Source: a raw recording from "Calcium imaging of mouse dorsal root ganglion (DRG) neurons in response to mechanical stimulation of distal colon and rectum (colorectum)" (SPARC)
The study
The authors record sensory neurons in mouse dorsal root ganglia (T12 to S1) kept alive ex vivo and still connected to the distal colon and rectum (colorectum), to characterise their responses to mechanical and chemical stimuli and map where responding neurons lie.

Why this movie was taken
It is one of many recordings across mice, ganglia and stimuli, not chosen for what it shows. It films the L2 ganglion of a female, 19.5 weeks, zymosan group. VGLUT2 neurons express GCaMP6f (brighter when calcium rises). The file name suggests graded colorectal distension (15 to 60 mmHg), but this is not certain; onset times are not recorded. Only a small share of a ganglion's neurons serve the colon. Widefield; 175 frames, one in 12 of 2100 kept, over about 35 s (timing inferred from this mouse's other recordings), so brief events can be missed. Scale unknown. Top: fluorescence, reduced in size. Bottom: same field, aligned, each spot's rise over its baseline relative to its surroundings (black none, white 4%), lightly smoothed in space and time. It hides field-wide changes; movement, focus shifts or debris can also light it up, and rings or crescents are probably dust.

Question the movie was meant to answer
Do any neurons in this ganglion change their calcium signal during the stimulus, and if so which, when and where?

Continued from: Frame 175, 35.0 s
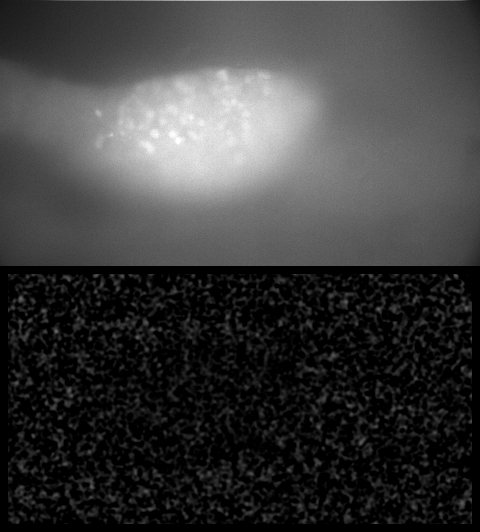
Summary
L2 sensory neurons carry signals from the periphery to the spinal cord. When spikes invade a soma, calcium enters through voltage-gated channels and GCaMP6f brightens, then dims as calcium is cleared. Dozens of VGLUT2 somata glowed steadily here, probably reflecting indicator level, depth and resting calcium more than firing.

From 0 to about 19 s, no soma showed a rise that built and held. The tissue was then displaced slowly from about 19 s and returned abruptly by 23.7 s. One compact, soma-sized spot in the upper middle rose from about 22.2 s, held from 22.9 to 23.7 s, fell to half by 24.1 s and was gone by 25.3 s. It kept its place and strength as the tissue returned, so it was probably a neuron firing repeatedly. A jolt at 25.3 to 25.5 s, about twice as large, displaced the ganglion for about five seconds, until it sprang back at 30.2 to 30.4 s. Arcs appeared and vanished with both shifts, inside and outside the ganglion, so they were probably dust. The neurons were otherwise quiet to 35 s.

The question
Yes, probably one: a dim cell between the brightest pair of somata and the upper border brightened by about 2% over its surroundings from about 22.2 to 25.2 s. It is best seen at 22.9 to 23.7 s, and at 23.7 s it stands alone after the arcs have gone. The same site brightened at about 14.7 to 18 s in a second distension recording of this ganglion, before any comparable shift, which supports a real neuron but not a fixed link to one pressure. In the other in-focus somata, strong, sustained firing is unlikely, since their relative brightness held. The brightest marks, at 27.4 s, are bright–dark pairs that also occur where no cell bodies are visible, so they are not evidence of firing. Whether the cell responded to distension is not settled: onset times are not recorded, and brief spiking or deep, blurred cells could be missed.

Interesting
1. The ganglion was displaced and held twice, for nearly five seconds each, the second time about twice as far. Comparable experiments distend the colorectum in 5 s steps of 15, 30, 45 and 60 mmHg [PMC6513768]. A second distension recording of this ganglion repeats the two shifts at nearly the same times, an S1 distension recording shows four growing steps, and the shear recordings opened for comparison show no such steps. The shifts are therefore probably the two strongest steps pulling on the tissue; recording pressure alongside would settle it.

2. The responding neuron began about three seconds into the first hold, outlasted it by about 1.5 s and stayed silent in the larger one. In L5 to S1, muscular colorectal afferents classed as low- or high-threshold responded at 30 mmHg and all higher steps [PMC6513768], so this cell does not behave like one. It could be firing spontaneously or serving another tissue. I am fairly confident that it is a neuron, not of what drove it. Repeated steps, analysis of all 2100 frames and retrograde labelling from the colon would test it.

3. The other visible neurons showed little ongoing discharge despite the zymosan grouping. Any sensitisation may spare these cells, or alter evoked more than spontaneous firing; poor viability is also possible. I am fairly confident of the quiet, not of its reason. Nerve stimulation or high potassium at the end would test excitability, and untreated mice the zymosan effect.

